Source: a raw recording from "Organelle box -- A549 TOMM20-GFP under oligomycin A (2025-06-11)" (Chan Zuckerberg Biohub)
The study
Live, uninfected A549 human lung adenocarcinoma cells, endogenously GFP-tagged at TOMM20 (mitochondrial outer membrane), were given oligomycin A (0.5 or 5 µM), which blocks mitochondrial ATP synthase, or DMSO vehicle. Filming began 3 h or 21 h after treatment, with nine fields per condition.

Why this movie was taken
It is one field of the 5 µM, 21 h condition, in a collection that allows comparison by dose, treatment time and vehicle. It was not selected for what it shows and may be uneventful. Top left: TOMM20-GFP; top right: brightfield, one plane; bottom left: nuclear stain; bottom right: merge, GFP green, nuclei magenta. Only 3 frames, at 21, 22 and 23 h after treatment; cells can move, divide or detach unseen between them. Spinning-disk confocal, 0.349 µm per pixel. GFP is a maximum projection that may not span the cells' whole depth. Contrast is fixed, gamma 0.7; bright parts may saturate. Bleaching, drift and focus are uncorrected, so intensity or sharpness changes need caution. Fields of one well may overlap and are not independent replicates.

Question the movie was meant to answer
How do the distribution and shape of TOMM20-labelled mitochondria, the nuclei and the cells look late in oligomycin A treatment, and do they change over these frames?

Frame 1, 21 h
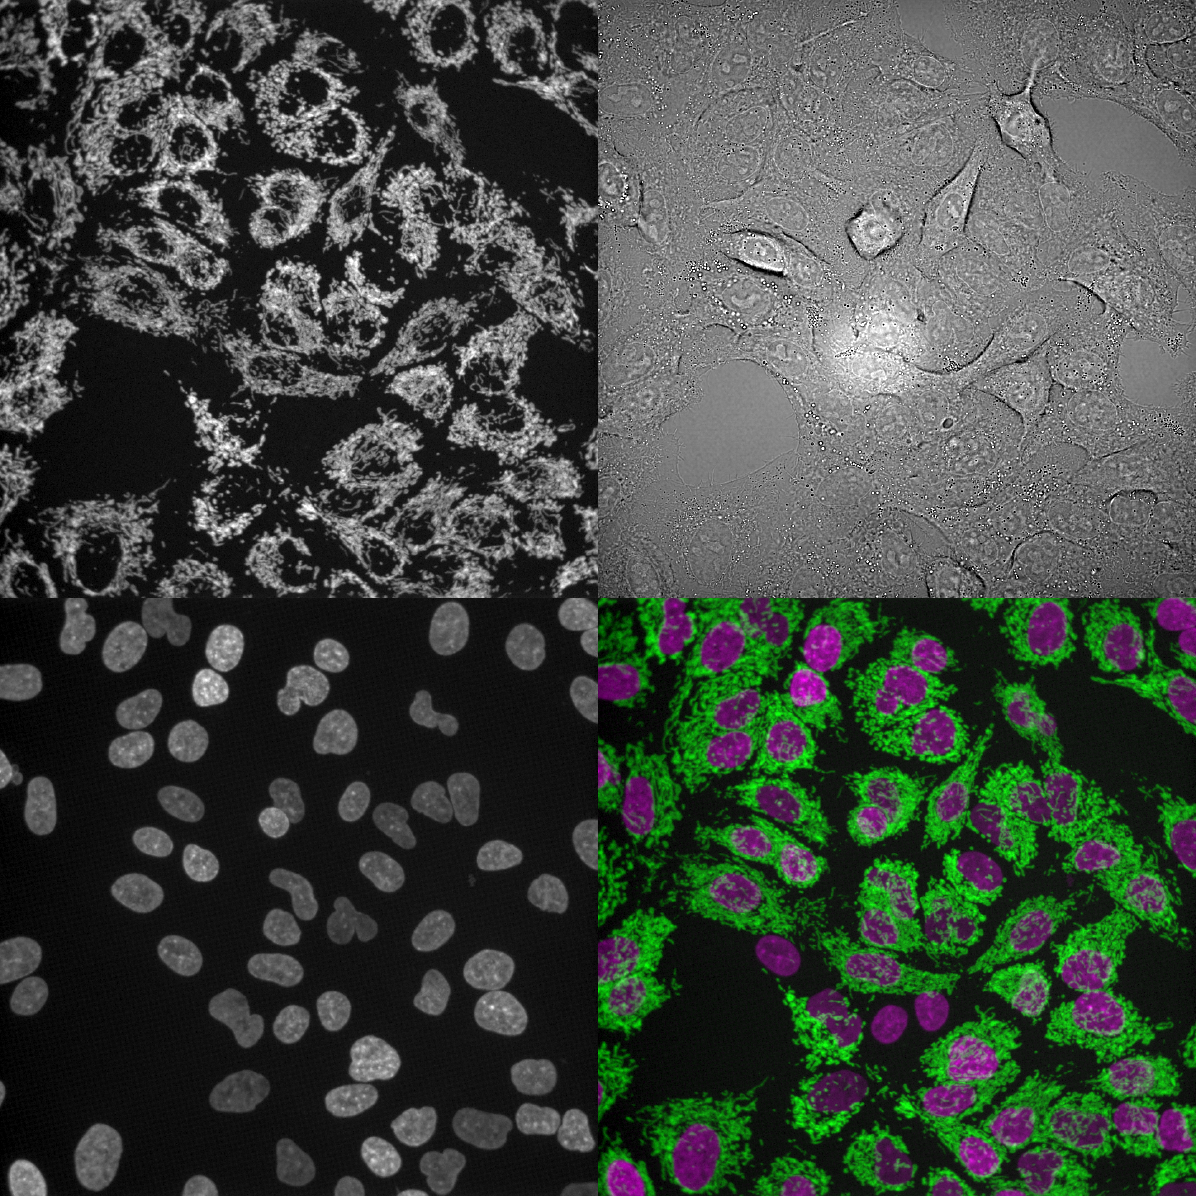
These A549 lung carcinoma cells carry GFP on TOMM20, a receptor of the outer-membrane import complex, so the signal maps where mitochondria are and how they are shaped, but not their membrane potential or ATP output. Normally, respiration pumps protons out of the matrix and ATP synthase lets them back in to make ATP, while fusion and fission set mitochondrial length. Oligomycin A blocks the synthase's proton channel. In other work this slows respiration, tends to raise membrane potential and shifts ATP supply to glycolysis, which A549 cells can usually lean on; mitochondria may also fragment.

After 21 h at 5 µM, most cells remain attached and spread, with smooth-edged nuclei and visible nucleoli, so there is no sign of wholesale death. Their mitochondria are mostly short rods and threads, packed around the nucleus and thinning toward the periphery, rather than uniformly reduced to dots. A few cells are compact or drawn out, and several nuclei are lobed, which could reflect earlier faulty divisions or ordinary A549 variability. Three nuclei beside a cell-free gap lack surrounding TOMM20 signal, probably because those cells do not express the tag. I see no clear mitotic figures. Without the vehicle or an earlier frame, none of this can be assigned to oligomycin.

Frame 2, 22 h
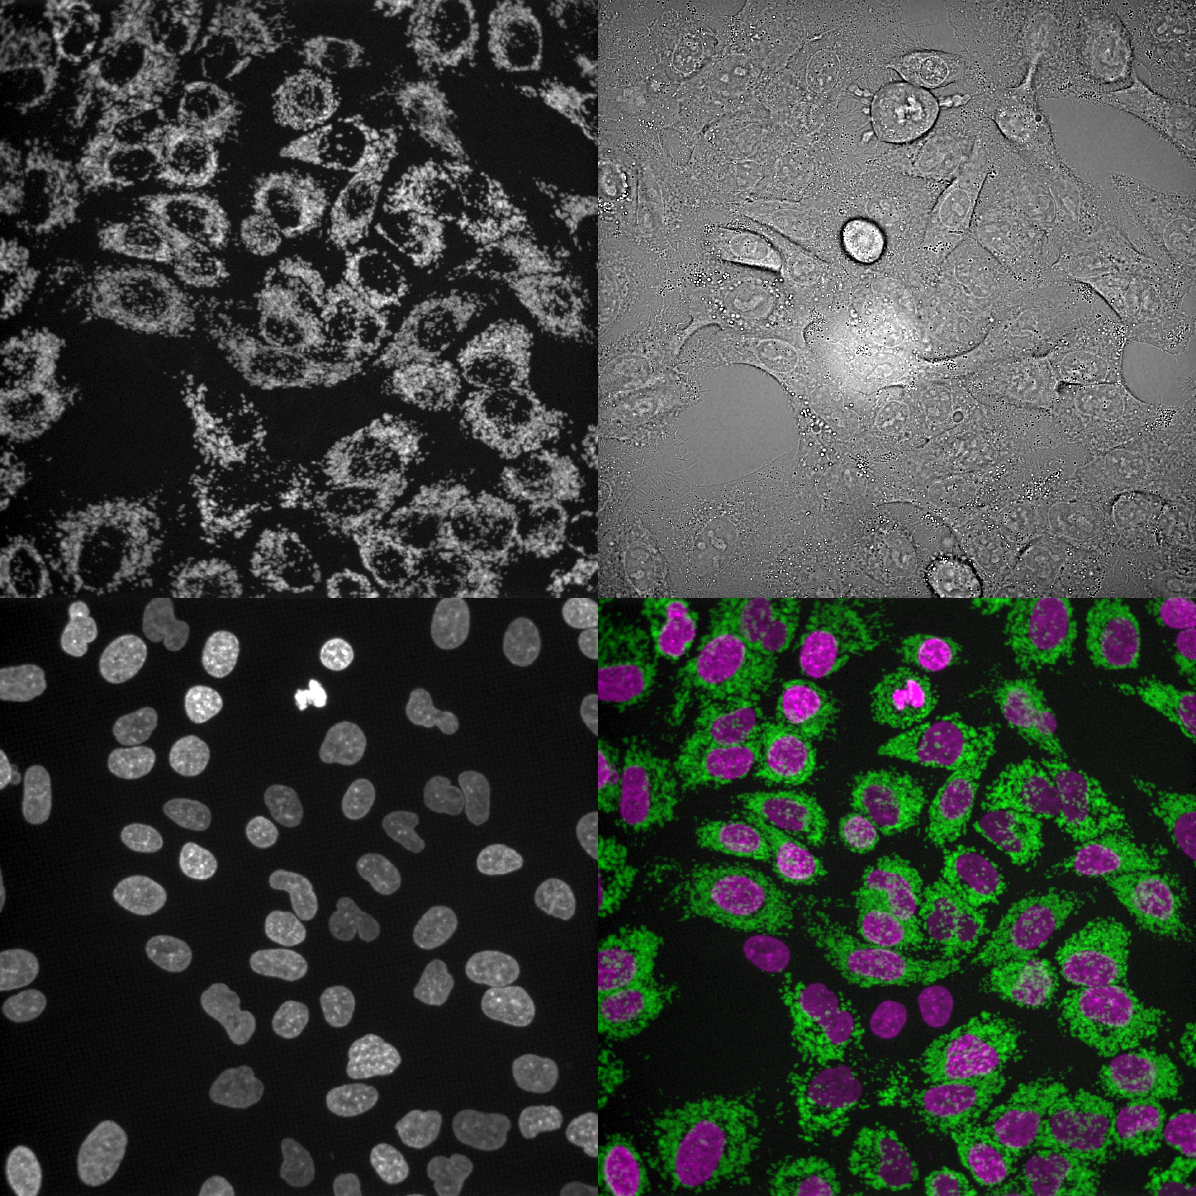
The mitochondrial networks are breaking up across the field: within an hour many rods and threads around the nuclei have become short rods and dots, and strongly elongated pieces fall from about 19% to 12% of those resolved, in spread interphase cells as well as rounded ones. Fission has probably outpaced fusion, through DRP1 constriction, OMA1 cleavage of the fusion protein OPA1, or both; in RPE1 cells oligomycin triggered that cleavage only when they depended on respiration (PMC4021475). A synchronous change after 21 h of drug suggests a new stress, perhaps light from the first exposure or handling. Vehicle fields filmed the same way shorten less over this hour, so oligomycin could sensitise cells, for instance by preventing the synthase from running backward to support membrane potential. Focus loss alone is unlikely to explain the shortening. TOMM20 signal also drops by about a fifth, roughly twice the loss in vehicle, so bleaching may explain only part. Nuclear stain already rises by about 16% in the typical nucleus, without nuclear shrinkage.

One cell, probably the one with the lobed nucleus, has entered mitosis: it has rounded up on tethers to the substrate, with condensed, irregularly branched chromosomes. This may be prometaphase or a multipolar plate, and it shows that mitotic entry is not wholly blocked, though not that division can finish. The compact cell nearby has also rounded, but its small nucleus remains uncondensed, so detachment or early death is likelier than mitosis. The three unlabelled nuclei remain intact.

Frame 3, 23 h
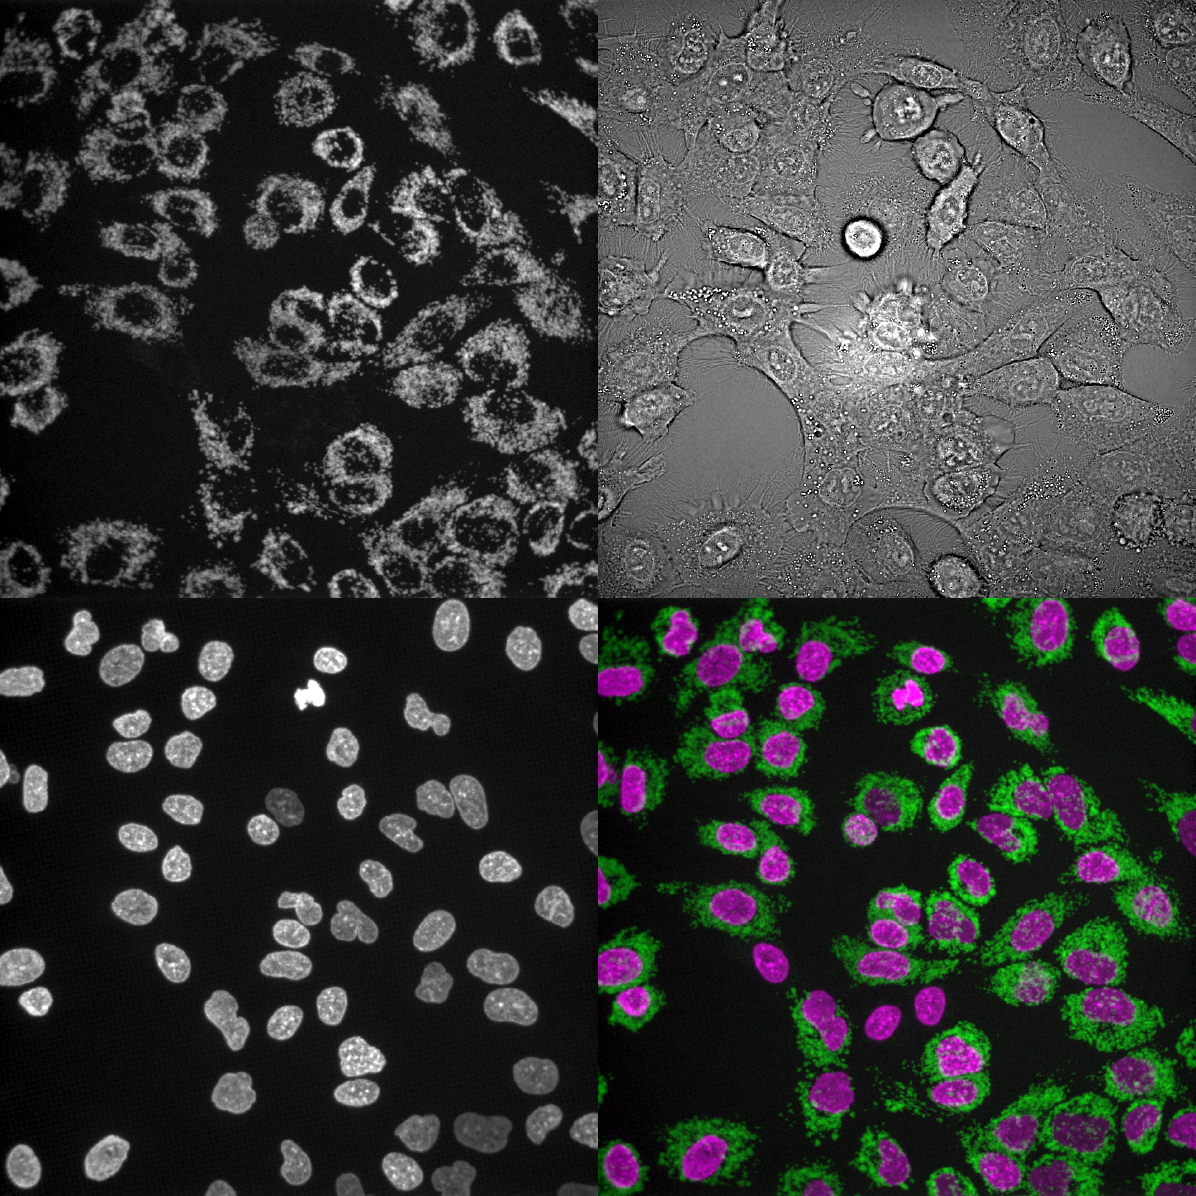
The cells are now losing their spread shape. Many have contracted toward their nuclei, leaving retraction fibres on the substrate, and their still-fragmented mitochondria are drawn into tighter perinuclear rings with no recovery of threads. Brightfield focus may exaggerate the fibres, but the smaller TOMM20 territories and widened gaps support real retraction. Weakening adhesions under continuing actomyosin tension would explain this, perhaps through energy stress, though ATP was not measured. The response is uneven: in a crowded group at one corner of the field most cells stay flat and their nuclei do not brighten, although their mitochondria are just as short. Fragmentation therefore does not force a cell to retract within the hour.

Elsewhere most nuclei are smaller, brighter and more wrinkled; across the field the typical nucleus loses about 14% of its area and gains about half again in stain. Less flattening and denser chromatin probably contribute; continued dye uptake or weaker ATP-driven dye export could also brighten them. Some vehicle nuclei also brighten and shrink slightly, so neither change is specific to oligomycin. The TOMM20-negative nuclei shrink by 10 to 17%, so the tag is not required, and light stress remains possible. Several cells are blebbing, including a pair of nuclei's worth of cytoplasm in the central cluster and a separate cell whose lobed nucleus has shrunk sharply, suggesting injury or early death, while widespread nuclear fragmentation is absent.

The mitotic cell's chromosomes are almost unchanged after an hour, suggesting delayed or arrested mitosis. The small rounded cell also persists with an uncondensed nucleus.

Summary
Respiration pumps protons out of the mitochondrial matrix, and ATP synthase normally lets them back in to make ATP. Oligomycin A blocks that return path, so A549 cells probably rely largely on glycolysis. TOMM20-GFP reports where mitochondria are and how they are shaped, not ATP or membrane potential.

At 21 h most cells were spread, with smooth-edged nuclei and short rods and threads of mitochondria packed around them. By 22 h many of these had shortened to dots across the field, as expected if fission outpaced fusion, and focus loss alone is unlikely to explain it. One cell had rounded into mitosis and a compact neighbour had also rounded, its nucleus uncondensed. By 23 h many cells had retracted, leaving fibres on the substrate, and their mitochondria formed tighter perinuclear rings without regaining threads. Most nuclei were smaller (typically by about 14%), brighter and wrinkled, and several cells were blebbing, but a crowded group at one corner stayed largely flat. The mitotic cell had not visibly progressed. Widespread nuclear fragmentation did not appear.

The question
This movie, read beside other fields, answers the question partly. The 21 h frame shows attached cells with perinuclear, mostly short rod and thread mitochondria and intact nuclei, some of them lobed. Two vehicle fields at the same hour have mitochondria of similar measured length, and lobed nuclei too, so this first frame shows no clear drug effect on length. The cells then change quickly: mitochondria fragment by 22 h, and cells retract and nuclei shrink by 23 h. Vehicle mitochondria also shorten during filming, but less in the first hour, and vehicle cells retract far less; nuclei there shrink by about 5 to 7% in the last hour. One field each of 0.5 µM at 21 h and 5 µM at 3 h also deteriorated during filming, the latter most severely. The simplest reading is that oligomycin makes cells more vulnerable to filming or handling, but one or two fields per condition cannot prove it. Part of this field is also imaged in a neighbouring field, so some cells probably receive extra light, and TOMM20 loss is steeper there. Three hourly frames leave the onset and exact extent of fragmentation uncertain.

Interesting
First, mitochondrial fragmentation at 22 h precedes most cell retraction at 23 h, and the corner group fragments while staying flat. A shared stress may reach mitochondria first, or energy failure may weaken adhesion when added to a larger light dose. I am fairly sure of the order, unsure of the cause. Imaging minutes apart with membrane-potential and ATP sensors, in vehicle and drug, with reduced-light and unimaged control wells, would separate these.

Second, nuclear responses differ: TOMM20-negative nuclei shrink and brighten, while one nucleus beside the small rounded cell stays about as dim at 23 h as before and its cell keeps a broad mitochondrial territory. This could reflect differing stress tolerance, dye handling or light dose. My confidence in the cause is low. Nuclear z-stacks with a histone tag and a viability dye would test it.

Third, the mitotic cell keeps nearly the same branched chromosomes from 22 to 23 h, whereas a metaphase cell in a vehicle field divided within one hourly interval. This suggests delay, possibly from a multipolar spindle. Confidence is moderate for delay and low for mechanism, with one cell on each side. Tubulin and centrosome imaging every few minutes, across vehicle and drug, would test it.

